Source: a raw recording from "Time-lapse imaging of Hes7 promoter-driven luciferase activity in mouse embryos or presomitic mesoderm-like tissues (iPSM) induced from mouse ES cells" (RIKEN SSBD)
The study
Hes7 is a core gene of the mouse segmentation clock, which times somite formation from the presomitic mesoderm (PSM). The authors imaged a Hes7-promoter luciferase in PSM-like colonies induced from ES cells and in PSM explants from E10.5 embryos, each with or without the BET bromodomain inhibitor I-BET 151.

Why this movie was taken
It is the treated explant, a cultured E10.5 tail in 20 µM I-BET 151 (time of addition not recorded, presumably present throughout), at 37 C with 1 mM luciferin. A DMSO control explant was recorded on a different day. Three panels show the same field: left, bright-field; middle, bioluminescence of destabilised luciferase (green, 270 s exposure), reporting Hes7 promoter activity; right, overlay. Posterior (tail bud) is down and anterior up, inferred from morphology. There are 87 frames, 5 min apart, from 0 to 7 h 10 min; the first is the 24th acquired, about 2 h after imaging began (inferred), so the start is not shown. Pixel size is unknown. Cosmic-ray spikes and background were removed and luminescence lightly smoothed. Contrast is fixed through the movie, so brightness compares over time but not with other movies.

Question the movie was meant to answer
How does Hes7 promoter activity behave over time and along the explant in the presence of I-BET 151, and what happens to tissue shape and segmentation?

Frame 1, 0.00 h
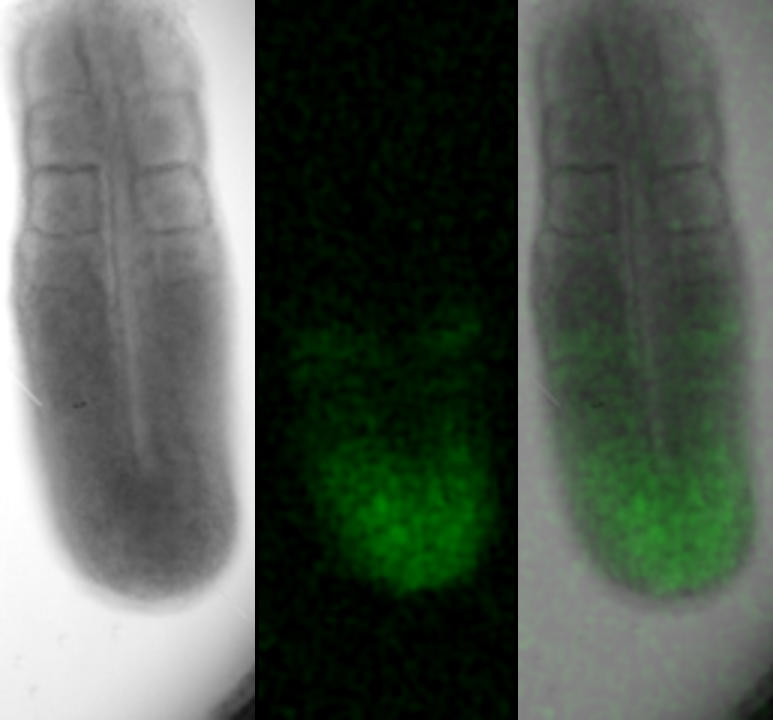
This explant is the growing tail of an E10.5 embryo. Its tail bud supplies cells to two strips of presomitic mesoderm (PSM) flanking the neural tube and notochord, and the anterior end of each strip is cut into somites. In normal mouse PSM, Hes7 protein represses its own promoter and is quickly degraded, so transcription restarts roughly every 2 to 3 h. Neighbouring cells stay in phase partly through Notch signalling, and activity sweeps from tail bud to anterior PSM, where each cycle helps set one somite pair. BET proteins such as BRD4 bind acetylated chromatin and promote transcription. I-BET 151 blocks that binding, so the test is whether the promoter can keep firing in repeated, travelling pulses.

The drug has probably already been acting for some time, yet the tissue is still patterned and Hes7 is on. Paired somites have sharp borders anteriorly, and a faint furrow behind the last clear pair suggests another is being marked off. The reporter is strongest in the tail bud and posterior PSM, with a weak band on both sides of the anterior PSM beyond a dimmer gap; the somites are silent. That band is probably an earlier wave ending while a new one builds posteriorly, but one frame cannot show movement.

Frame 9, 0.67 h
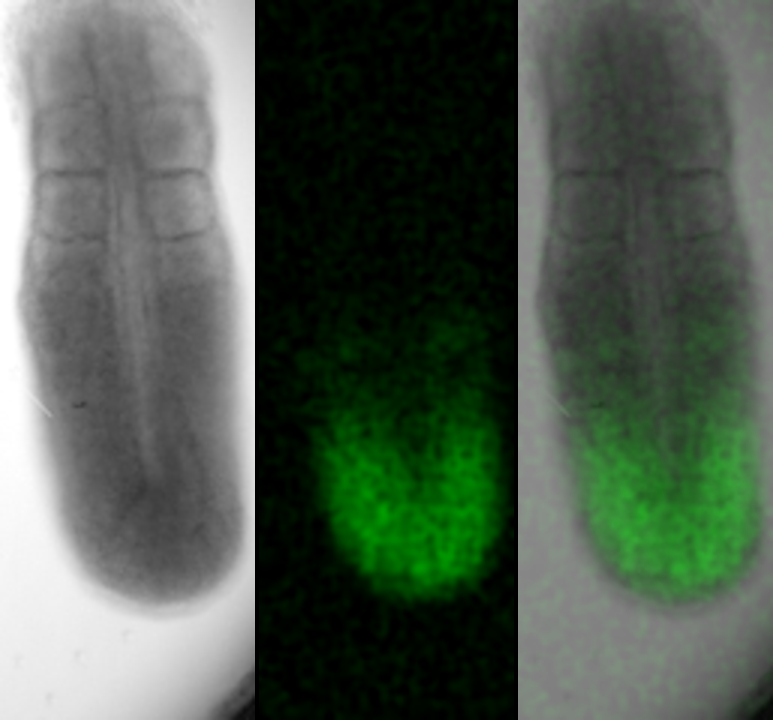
The posterior PSM is in the rising phase of a Hes7 cycle, so 20 µM I-BET 151 has not stopped the promoter from firing here. Luciferase climbs steadily in the tail bud, by about half, and its front moves anteriorly along both flanks, by roughly half a somite length on the left and nearly a whole one on the right, forming a U around the non-expressing midline tissues. Cells probably stay largely in place while progressively more anterior PSM cells switch on, each slightly later in phase than its posterior neighbour. Both sides advance, but the right is already a little ahead.

The weak anterior band loses about a third of its luciferase on the left and little on the right, while the gap behind it starts to fill, so band and new front begin to merge into a haze. Because the luciferase is unstable, the loss on the left fits promoter shutdown there and supports the earlier reading of an old wave ending as a new one builds; on the right the two cannot yet be told apart. The DMSO explant begins with the same pattern and its anterior band also fades over the first hour as a new wave rises behind it, so this phase looks normal. No new somite boundary has formed: the faint furrow has not sharpened, and is now harder to see, perhaps through a focus change.

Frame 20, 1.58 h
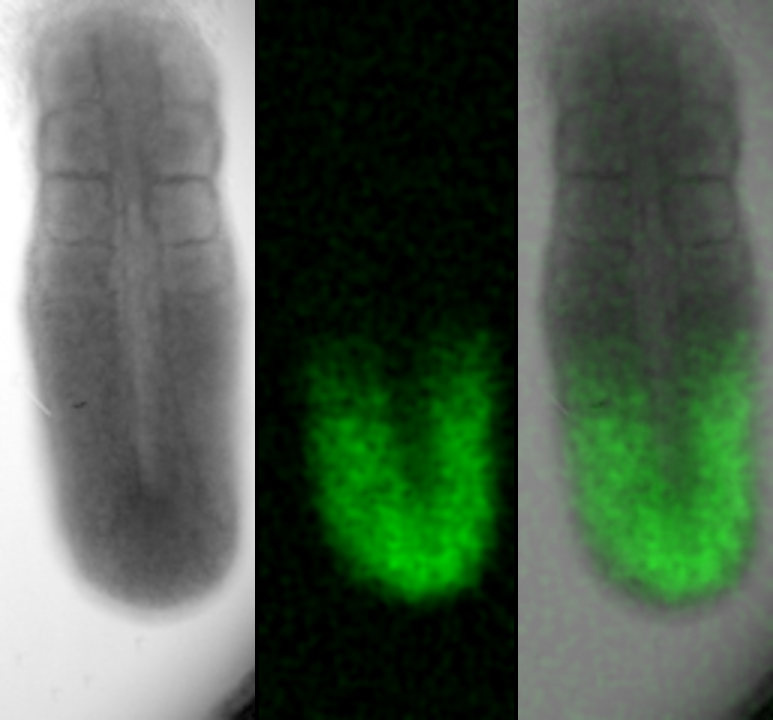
The Hes7 pulse is still building and spreading, now about 1.6 h into its visible rise. The two PSM strips switch on progressively further forward, by very roughly a somite length, turning the U into longer arms beside the silent midline. They reach the region where the old anterior band lay, while the haze beyond them has mostly gone, so that earlier wave has ended and a new one is replacing it. The right arm looks slightly ahead, but the sides remain broadly in step.

The tail bud has not begun to switch off: its luciferase keeps rising at a steady pace, by nearly 40% over this interval. Hes7 repression has therefore probably not yet overtaken activation there. A long on-phase under BET inhibition could look like this, but so could a normal broad wave: in the DMSO explant, parts of the tail bud also brighten for 2 h or more.

The tissue behind the last somite pair stays paler for nearly a somite length, still bounded only by the faint furrow present at the start, without a sharp new border. The tail has not measurably lengthened.

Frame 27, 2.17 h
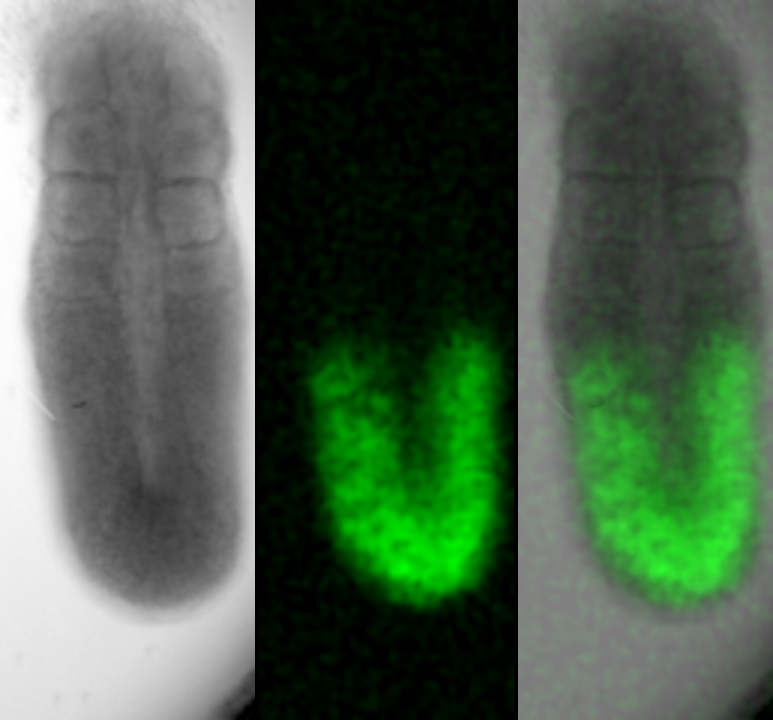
The Hes7 wave is now intensifying more than it travels. PSM cells along both arms raise their luciferase, most obviously at the anterior ends, where it doubles while the tail bud gains under a third; the foot of the leading edge stays at nearly the same level and the edge becomes more abrupt. Anterior cells that had only begun firing are therefore catching up in phase. The edge may have reached the limit of PSM still able to fire, since waves normally slow and narrow there. The right arm is more uniformly bright and slightly ahead of the patchier left.

The tail bud still brightens, with no posterior trough after nearly 2.2 h. That alone does not show slowed repression, because the tail bud of the DMSO explant also rises on one side for 2 to nearly 3 h and stays lit while waves leave it. The clearer contrast is in the arms: from a similar starting pattern, DMSO anterior PSM peaked at about 2 h, whereas here the arms are still climbing. A delayed turn-off under I-BET 151 is plausible, but one explant per condition on different days leaves it unproven.

Segmentation has not advanced. The faint transverse line behind the last pair, now clearest on the left and just anterior to the expressing cells, is the furrow seen at the start: it lies most of a somite length behind the last border, as before, and is not a cleft.

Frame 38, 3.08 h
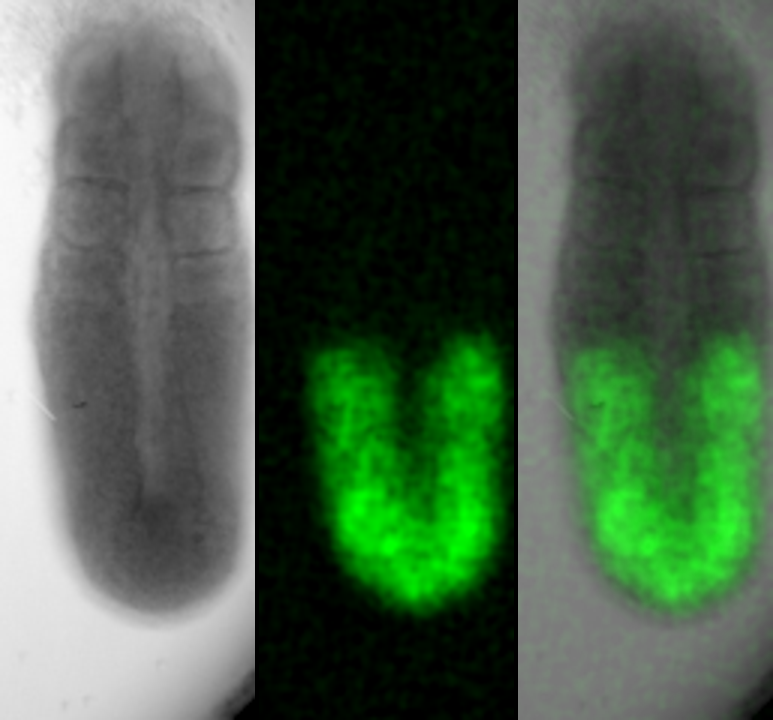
The Hes7 wave has stalled in a broad on-state: the tail bud and both PSM arms keep firing together, while the anterior edge has barely moved for most of an hour. The left arm, earlier patchy, fills in to come closer to the right, so lagging cells have reached a similar phase and the two sides now match better.

The tail bud's long rise is levelling off. It passes its maximum at about 2.75 h, its tip slips slightly, and the strongest luciferase shifts to the posterior PSM on either side. This could be repression starting at the posterior end, but the change is small and no trough has opened. Much of the arms reaches its plateau at nearly the same time, so the phase delay that separated posterior from anterior cells during the rise has largely gone. In the DMSO explant, from a similar starting pattern, the mid-anterior PSM peaked before 2 h and had lost about two-thirds of its luciferase by 3.1 h while the tail bud stayed lit. Here the arms have not dimmed, so prolonged, more uniform activity under I-BET 151 looks more likely; slow culture or differences between explants remain alternatives.

The faint line behind the last somite pair has not deepened into a cleft, whereas the DMSO explant had drawn a new border by this time. The tail has not clearly lengthened.

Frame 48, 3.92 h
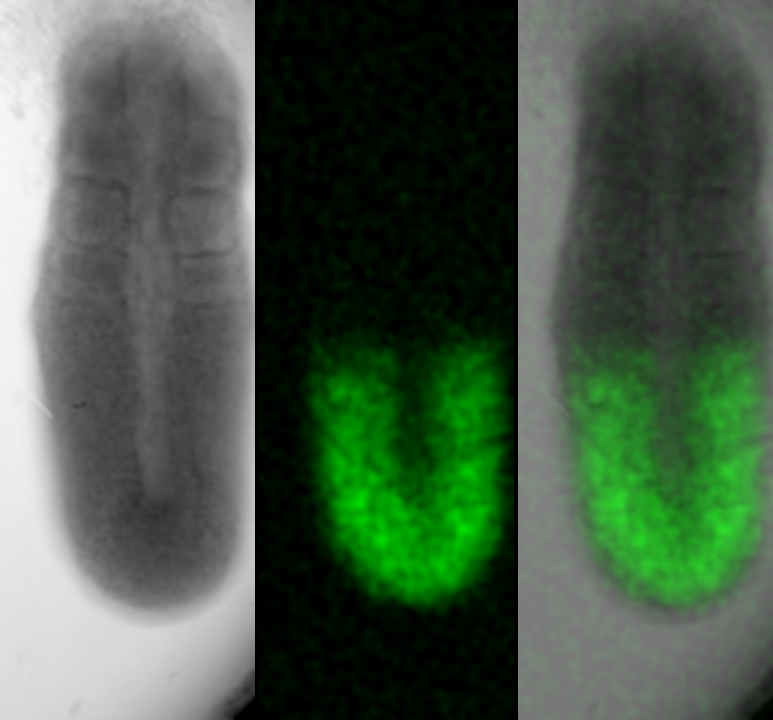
The Hes7 on-state is now waning, and the anterior end goes first. Luciferase at the anterior ends of both arms falls by about 40%, against roughly a quarter in the tail bud and only 10 to 15% in the middle of the arms, most clearly after about 3.3 h. The bright edge therefore slips back by about a third of a somite length and the strong posterior flanks fade until the U is more even. The posterior decline is modest: DMSO luciferase can halve in about 22 min, which would leave only a fifth after 50 min without synthesis, so the promoter is still firing at a reduced rate.

This order is unlike a normal wave, which dims behind itself while persisting anteriorly. No posterior trough opens, which weakens the earlier hint of repression starting at the tail tip. Anterior cells may be maturing out of the Hes7-competent PSM, or losing promoter drive first under I-BET 151; slow repression, or falling tissue health or luciferin, could add a general decline. Renewed firing would favour repression by a working feedback loop.

The line behind the last somite pair is somewhat easier to see, but it keeps the same spacing and faintness as the original furrow, so this is probably focus and not segmentation progressing. The tail has not lengthened.

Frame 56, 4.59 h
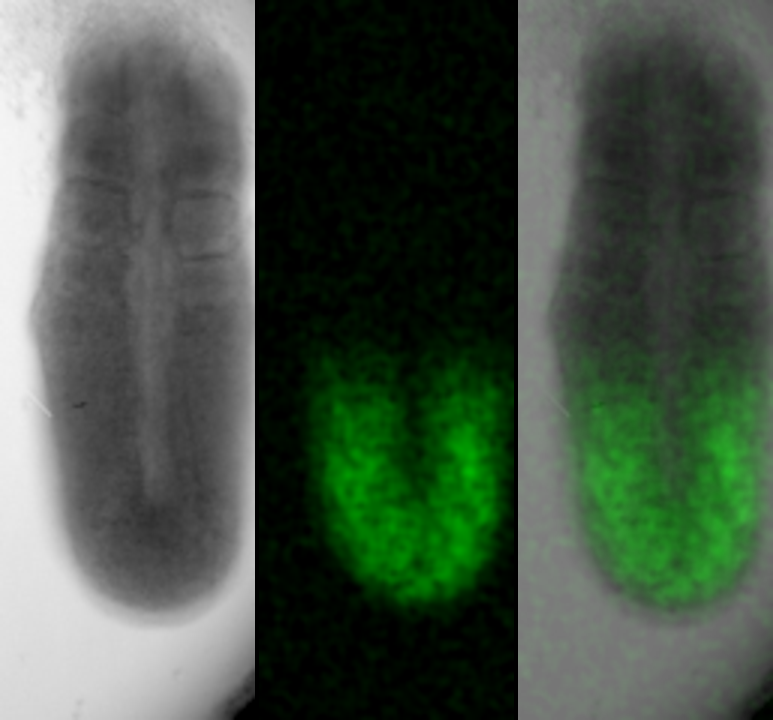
Hes7 promoter output keeps falling across the posterior domain, but unevenly, and no new pulse has started. The anterior ends of both arms lose about half their luciferase, the tail bud nearly a third, and the middle of the right arm only about a tenth. The bright edge slips a further third of a somite length toward the tail, leaving haze ahead of it. The left arm and tail bud now look dimmer than the middle of the right arm, so the sides are less matched, though no distinct band has separated off to travel anteriorly.

The active domain is thus shrinking from its anterior end while the mid-PSM holds out longest. After more than an hour of decline, the posterior PSM still glows clearly, which with an unstable reporter points to continuing transcription at a decreasing rate rather than an abrupt shutoff. Dwindling promoter drive under I-BET 151 that affects maturing anterior cells first would fit, as would weak Hes7 feedback with a general loss of health or luciferin on top. An anterior rise against the posterior fall would have argued for a normal wave, and none appears; the DMSO arms, by contrast, have lit up a second time by now.

Segmentation has not visibly advanced: the faint line behind the last somite pair is no deeper, and the left somite borders blur, probably partly from focus.

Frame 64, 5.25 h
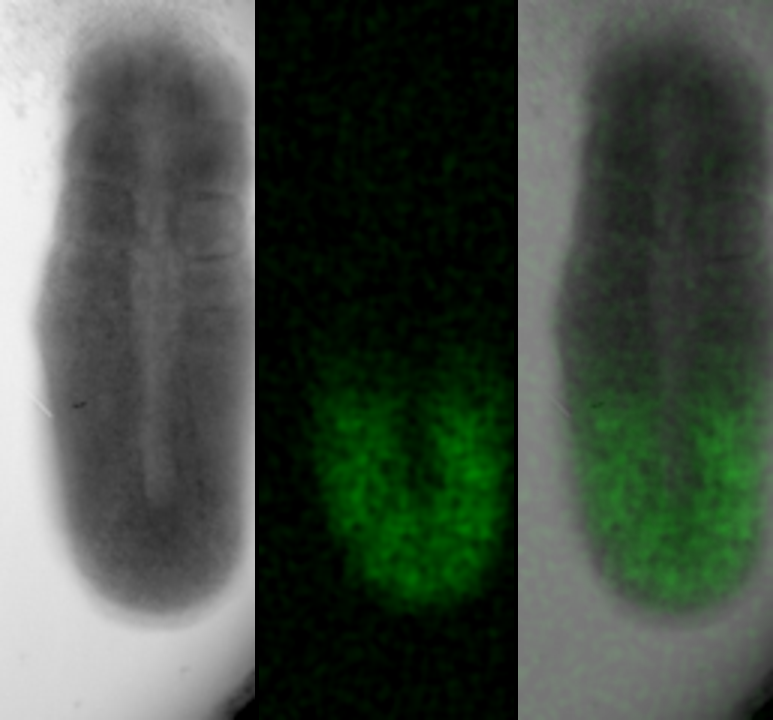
The Hes7 promoter is still winding down without starting a new cycle, now about 2 h into the decline. Luciferase falls faster than before and more evenly, by roughly 35 to 45% in the tail bud and along both PSM arms, leaving a dim U whose strongest remnant is still the middle of the right arm. Relative to that remnant the bright edge barely moves, so after its earlier retreat the domain is now mostly dimming in place. This fits a shared loss of output better than a wave travelling forward.

The tail bud now halves in about 50 min, still slower than the roughly 22 min that luciferase can reach in the DMSO explant, so some transcription probably continues. Repression is therefore probably incomplete, or promoter drive is ebbing under I-BET 151; fading tissue health or luciferin cannot be excluded. Only a renewed rise would show that the oscillator still works.

On the right, the faint transverse line behind the last clear pair can still be made out at its original spacing. It is the furrow present from the start, has not become a cleft and has no clear partner on the left. The tail has not measurably lengthened.

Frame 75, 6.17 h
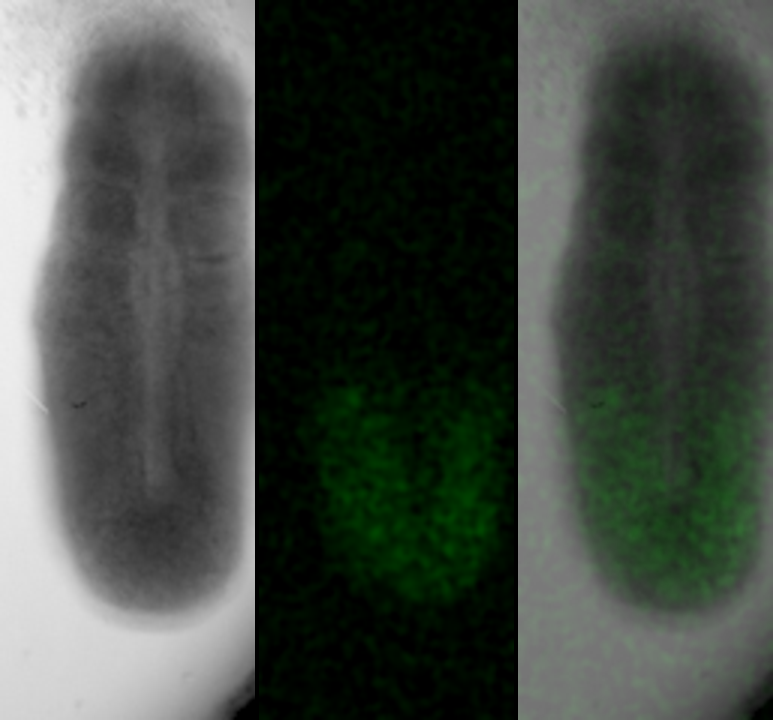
The Hes7 promoter is approaching the bottom of its long decline without restarting. Luciferase drops by about half across the tail bud and along most of both PSM arms, and by rather more at their already faint anterior ends, leaving a faint, patchy U. The middle of the right arm loses its lead, so the two sides are again nearly even. No band is left to travel forward, so the whole field is now losing output.

The fall has now lasted about 3 h after a rise of about 3 h. One full cycle would therefore exceed 6 h, whereas the PSM of the DMSO explant peaks again every 2.5 to 3.2 h, so the clock is either greatly slowed, running down, or no longer cycling. Waning transcription under I-BET 151 is increasingly plausible, but a deep, late trough is still possible. The DMSO explant, in the same luciferin, is still pulsing at this age, so luciferin running out is a less likely sole cause. The tissue keeps its outline, arguing against gross breakdown though not against weaker metabolism.

The faint right-hand furrow behind the last somite is no longer distinct, partly through focus, and no border has replaced it. The tail has not lengthened.

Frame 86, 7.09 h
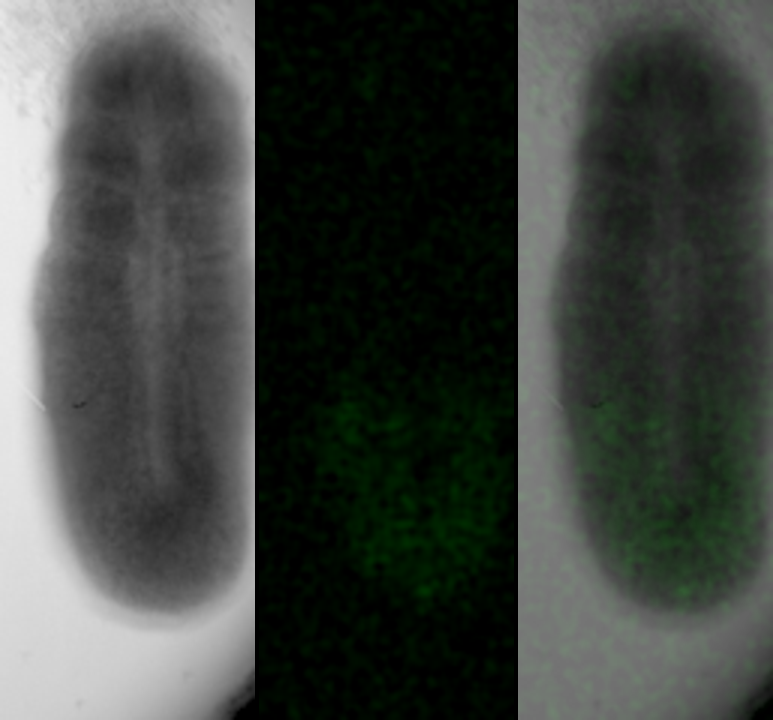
The Hes7 promoter has fallen to a low residual output, and no second pulse has begun. The tail bud and both PSM arms dim together to about a tenth of their peak, leaving a patchy haze that still stands clear of background. No region is rising: the tail tip is no brighter than the arms, and a brighter speck there is within frame-to-frame noise and is not a restart.

In this movie the PSM completes one broad pulse, rising for about 3 h and falling for about 4 h. In the same time the DMSO explant sent three waves forward from a tail bud that stayed lit. BET inhibition probably starves the promoter of transcriptional drive, or disables or slows the feedback loop so much that the next rise lies beyond the recording. Luciferin loss alone is less likely, since the DMSO explant still pulses at the same concentration, though its pulses also weaken; poorer health of this one explant could look the same.

The tail keeps its shape and its existing somites, with blurred borders, but has not measurably lengthened. Faint transverse lines on the right, behind the last clear somite, shift with focus, so no new somite is confirmed; the DMSO explant drew at least two new borders on each side and lengthened by about a fifth.

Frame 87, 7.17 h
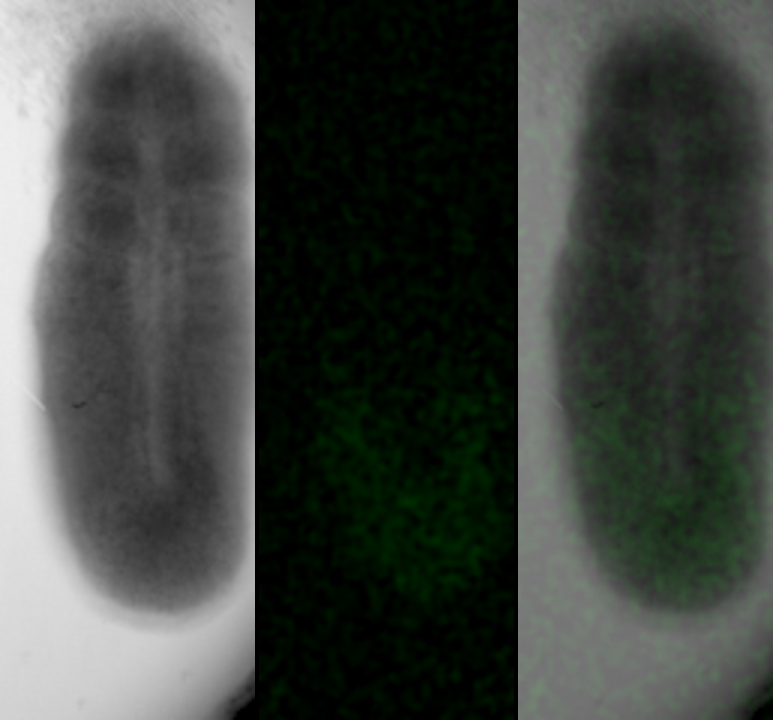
The Hes7 promoter does not visibly change in these last 5 min: the tail bud and both PSM arms hold the same faint luciferase, and no new pulse starts before the recording ends.

The remaining luciferase still outlines the U of tail bud and posterior PSM, while somites and anterior PSM stay near background. Some cells there therefore still have ATP, luciferin and probably weak Hes7 transcription, so this is a low residual output, not a complete shutoff. This makes wholesale tissue death unlikely, but partial loss of luciferin or metabolism could still contribute to the decline.

The movie thus ends at a low point after one broad pulse. It cannot tell a clock stopped by I-BET 151 from one slowed beyond 7 h. The tail's shape and somite borders are unchanged.

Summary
PSM cells flanking the neural tube normally fire Hes7 in pulses: Hes7 protein represses its own promoter, decays, and transcription restarts. Notch signalling helps neighbours stay in phase, and successive waves help set somite borders. In this explant in I-BET 151, a weak anterior band, probably an earlier wave ending, was fading or being overtaken by about 0.7–1.6 h while Hes7 output rose in the tail bud. Activity spread forward along both PSM strips and filled a bright U by about 2.2 h. It stalled there as a broad on-state near 3 h. From about 3.3 h the U dimmed, the anterior ends first and the middle of the arms last, with no clear posterior trough and no band travelling forward. Output was low by 6.2 h and about a tenth of its peak at 7.1–7.2 h, without a restart. Existing somites remained, with blurring borders, and the tail did not measurably lengthen. A faint furrow behind the last pair, present from the first frame, kept its spacing and never became a cleft.

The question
Largely answered for this one explant. With I-BET 151 present, Hes7 promoter activity makes one broad pulse: anteriorly spreading at first (0–2.17 h), then nearly stationary (3.08 h), then shrinking from its anterior end (3.92–4.59 h) and fading throughout (6.17 and 7.17 h). The DMSO explant starts with a similar pattern but sends three waves forward, recurring every 2.5–3.2 h, draws at least two new somite borders on each side and lengthens by about a fifth. Here existing segmentation is retained, but no new somite is confirmed and elongation is absent or too small to see. The contrast fits a drug effect but does not prove it, because there is one explant per condition, recorded on different days, and the first 2 h are missing. Nor can the movie separate a stopped clock from one slower than 7 h, or reduced transcription from declining metabolism; luciferin loss alone is less likely, since the DMSO explant still pulses at the end.

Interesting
1. The pulse rises from posterior to anterior but does not fall in that order. Luciferase reaches half its peak within about 0.6 h in most of the posterior PSM and near 1.6 h at the anterior ends; it falls back to half at about 4.1 h anteriorly, 4.7 h in the tail bud and 5.1 h in the middle of the arms. The wave's phase order may be lost while promoter drive ebbs. I am fairly sure of the pattern but not of its cause. Washing out the drug, adding fresh luciferin and imaging a constitutive luciferase would test this.

2. The new pulse stops near where the earlier anterior band lay, and its half-height edge then retreats by about two-thirds of a somite length between 3 and 4.6 h without a new border forming. Cells may still be maturing out of the oscillating PSM while segmentation has stopped, or anterior cells may simply lose Hes7 drive first. My confidence is moderate. Tracking the edge against labelled cells, and staining for Fgf/Wnt targets, Tbx6 and Mesp2, would help.

3. The cut anterior end rounds up, somite borders blur and the pale midline seems to widen between somites, whereas somite borders stay clearer in the DMSO explant. Wound contraction, somite softening or neural tube opening could explain this. My confidence is low, because focus changes. Confocal imaging of N-cadherin and F-actin in treated and DMSO explants would distinguish these.

